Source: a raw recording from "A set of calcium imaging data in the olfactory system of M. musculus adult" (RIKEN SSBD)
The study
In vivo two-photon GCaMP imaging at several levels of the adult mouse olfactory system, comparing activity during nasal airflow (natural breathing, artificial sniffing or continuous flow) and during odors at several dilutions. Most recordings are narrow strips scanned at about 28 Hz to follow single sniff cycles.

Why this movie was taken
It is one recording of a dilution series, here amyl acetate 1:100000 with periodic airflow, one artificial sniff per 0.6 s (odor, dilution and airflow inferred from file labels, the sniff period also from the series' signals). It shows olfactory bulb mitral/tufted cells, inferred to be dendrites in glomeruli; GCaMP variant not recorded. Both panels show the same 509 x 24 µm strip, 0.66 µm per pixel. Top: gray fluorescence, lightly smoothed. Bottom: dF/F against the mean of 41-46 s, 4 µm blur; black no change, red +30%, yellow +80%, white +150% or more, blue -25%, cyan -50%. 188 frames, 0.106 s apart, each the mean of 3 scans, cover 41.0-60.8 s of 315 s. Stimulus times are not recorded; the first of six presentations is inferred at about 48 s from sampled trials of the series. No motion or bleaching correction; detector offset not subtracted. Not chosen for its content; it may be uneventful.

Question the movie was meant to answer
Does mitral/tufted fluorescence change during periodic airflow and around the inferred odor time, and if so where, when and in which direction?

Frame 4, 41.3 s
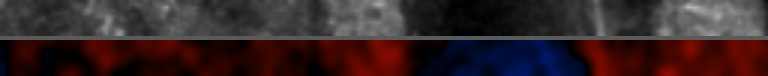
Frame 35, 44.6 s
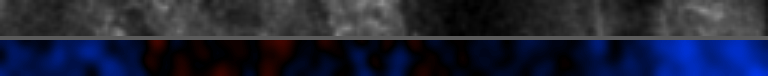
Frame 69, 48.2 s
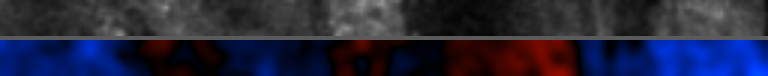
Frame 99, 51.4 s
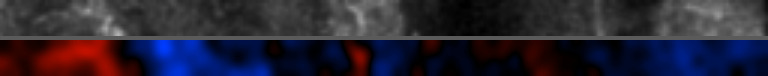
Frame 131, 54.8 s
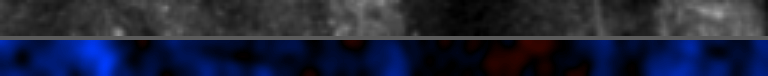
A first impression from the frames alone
Very dilute amyl acetate more than doubles fluorescence in two patches while the far tufts lose a third. Seen: the middle patch is strongly raised at 49.5 and 50.0 s while the far tufts are at their deepest low. The kymograph through the far tufts shows the deepest low of the movie near 49.5 s, with a residual rhythm riding on it. Notes: peaks of at least +150% and about +120%, far tufts about 32% down. Established: excitation and suppression can coexist in mitral/tufted output, through interglomerular inhibition or reduced sensory input. Inference: at 1:100000 only high-affinity glomeruli should be driven, so concurrent suppression of a third unit would suggest that a few active glomeruli are enough to suppress others. A preserved rhythm at a lower level is closer to subtraction than to loss of sniff drive.

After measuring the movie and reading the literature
Faint odor excites two patches, dims a third
In one recording, for two sniffs at about the time a very dilute odor was expected, two patches of a mouse's olfactory bulb roughly doubled in brightness while a third patch became dimmer than at any other sniff, a push-pull pattern already known in this brain region.

The tests that would settle this finding could not be run. No other presentation, dilution, no-odor trial, airflow trace or sensory-input movie was available. What follows is one presentation: two sniffs, two large excited patches and one dimmed patch.

Output-cell tufts in the olfactory bulb brighten with each puff of air even without odor. The far tufts do so strongly: a 0.599 s rhythm explains 87% of their variance outside the event. That ongoing activity makes a decrease visible.

At 48.94 s two patches jump. The left reaches about +123%; the middle exceeds the display limit and saturates the gray panel, so its peak is unknown. A small structure beside the thin process rises by 55%. The response lasts two sniffs. Calling it odor-evoked relies on the onset inferred for the series.

The far tufts move the other way. Their means, -0.157 and -0.171, are matched by 0 of 30 other sniffs, whose lowest is -0.078, and by 0 of 27 sham two-sniff windows. The gray panel shows the same. The quoted third is a single trough frame; the loss against ordinary sniffs is about 17%. The reader's first frame, 75, is an ordinary trough.

The peak loses about 0.25 and the trough about 0.11. Single-sniff amplitude falls by 34-41%, so a pure downward shift does not fit. After scaling for lower brightness only a 9-29% fall remains, so a change of gain is not established either. Against a selective effect, gap and left-field rhythms weaken by 17-18%, puncta by half, and the left field's first odor sniff is its weakest. Far weakens by 49% on the same measure, but a general airflow change is not excluded.

With the rhythm removed, far dims one frame after excitation and again on the second sniff. Frame binning and indicator decay prevent reading a circuit delay.

Artefacts are unlikely. Shifts are about 0.1 pixel, by a method that under-reads but detects an injected pixel; gross blur is excluded, small axial movement is not. The dark region does not dim. Blur from bright neighbours would add light.

Inhibition within the bulb is the likeliest cause, inferred rather than seen; reduced sensory input would look alike. A 24 µm strip cannot show that few glomeruli suffice. The nearest opened paper, PMC11908152, already reports coexisting excited and suppressed glomeruli, with suppression scaling with excitation; PMC8578712, PMC6597857 and PMC6367436 add related cases. What remains is one sniff-resolved example at high dilution, perhaps already plotted in the source paper, which could not be read.

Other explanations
1. Reduced sensory drive to the far glomerulus (odor directly inhibits its sensory neurons). FOR: the peak loses more (~0.25) than the trough (~0.11). AGAINST: nothing in this movie; needs axon imaging. ~24%.
2. Lower or altered airflow when the odor valve switches. FOR: gap, left-field and puncta rhythms also weaken (1, 1 and 0 of 27 sham windows lower). AGAINST: gap and left field fall only 17-18% against 49% for far in the same fit, and odor plainly arrives on the same sniffs. The left-field and puncta rhythms may be distorted by bright signal from the adjacent patch. ~11%.
3. Movement or focus change. FOR: far image correlation 0.880 vs 0.921. AGAINST: ordinary troughs give 0.889; measured shift ~0.1 px. Positive control: injected 1 and 2 px x-shifts are recovered as 0.54 and 1.28 px, so the method under-reads but would detect about 1 px. Texture contrast 0.172 vs 0.176 excludes gross blur only; a small axial shift into a dimmer plane is not excluded. ~4%.
4. Detector sag after bright pixels. AGAINST: dark region does not fall (gray 0.0161 to 0.0191), and the structure between the bright patch and far rises. FOR: slight gap dimming. ~2%.
5. Blood-volume absorption: too fast on and off (established knowledge). ~1%.
6. Chance weak sniffs: weak peaks occur before odor (+0.02, +0.05) but no mean is below -0.078. ~1%.

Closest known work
NEAREST OPENED: PMC11908152. Two-photon imaging of mitral/tufted glomeruli in awake mice. Same: excited and suppressed glomeruli coexist in a field, and suppression scales with excitation. Differs: 0.05-5.5% of saturated vapor, no artificial-sniff rhythm resolved in the passages read. Left as new here: only a single example at one dilution with each sniff resolved.
PMC8578712 (opened): excited and suppressed M/T tufts together; suppression persists after GABA-B block, so is largely not presynaptic inhibition of sensory terminals. Differs: no dilution series in the passages read.
PMC6597857 (opened): inhalation-linked suppression with GCaMP6f, also on clean air, rare (8 of 93 mitral, 5 of 240 superficial tufted responses); it states prevalence was higher in 2 Hz artificial inhalation (Economo et al. 2016). Differs: single cells.
PMC6367436 (opened): optogenetics; most neurons receive lateral inhibition from a handful of glomeruli (~5%).
PMC13116878 (opened): basal airflow-related activity lets glomeruli respond by decreases.
PMC9352350 (opened; abstract): low odor levels drive one or a few glomeruli in sensory input; no suppression match found in the passages read.
Economo, Hansen & Wachowiak 2016 Neuron: not found in search, not opened; known only through the papers above; may be closer.
PMC7335155 (abstract only): antagonism in sensory neurons; a lead for rival 1.

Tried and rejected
Ordinary trough: true for frame 75, rejected for the two sniffs. Simple subtraction: not supported as stated. My own first claims that the rhythm simply 'halves' and that other regions keep theirs were withdrawn or narrowed after a check: 'halved' is the two-sniff fit only, and gap, left field and puncta weaken.

Could processing have made it? The dimming is in both the dF/F and the gray panel, so the colour map and its baseline did not create it; both come from the same raw strip. The 3-scan average limits timing to ~0.1 s. The 4 µm blur spreads bright signal into neighbours and would brighten, not dim, far. Saturation hides the middle peak. Unsubtracted offset shrinks the percentages. The 20 s excerpt hides the other presentations. Slow drift is small (far +0.01 to +0.04 after 51 s).

Motion: a check, with injected-shift control; a check failed on a library argument. A check used wrong colour anchors, corrected in checks (residual about 1 grey level). Side observation, not pursued: left and middle patches stay ~9% and ~5% below baseline at 51-58 s; cause unknown.

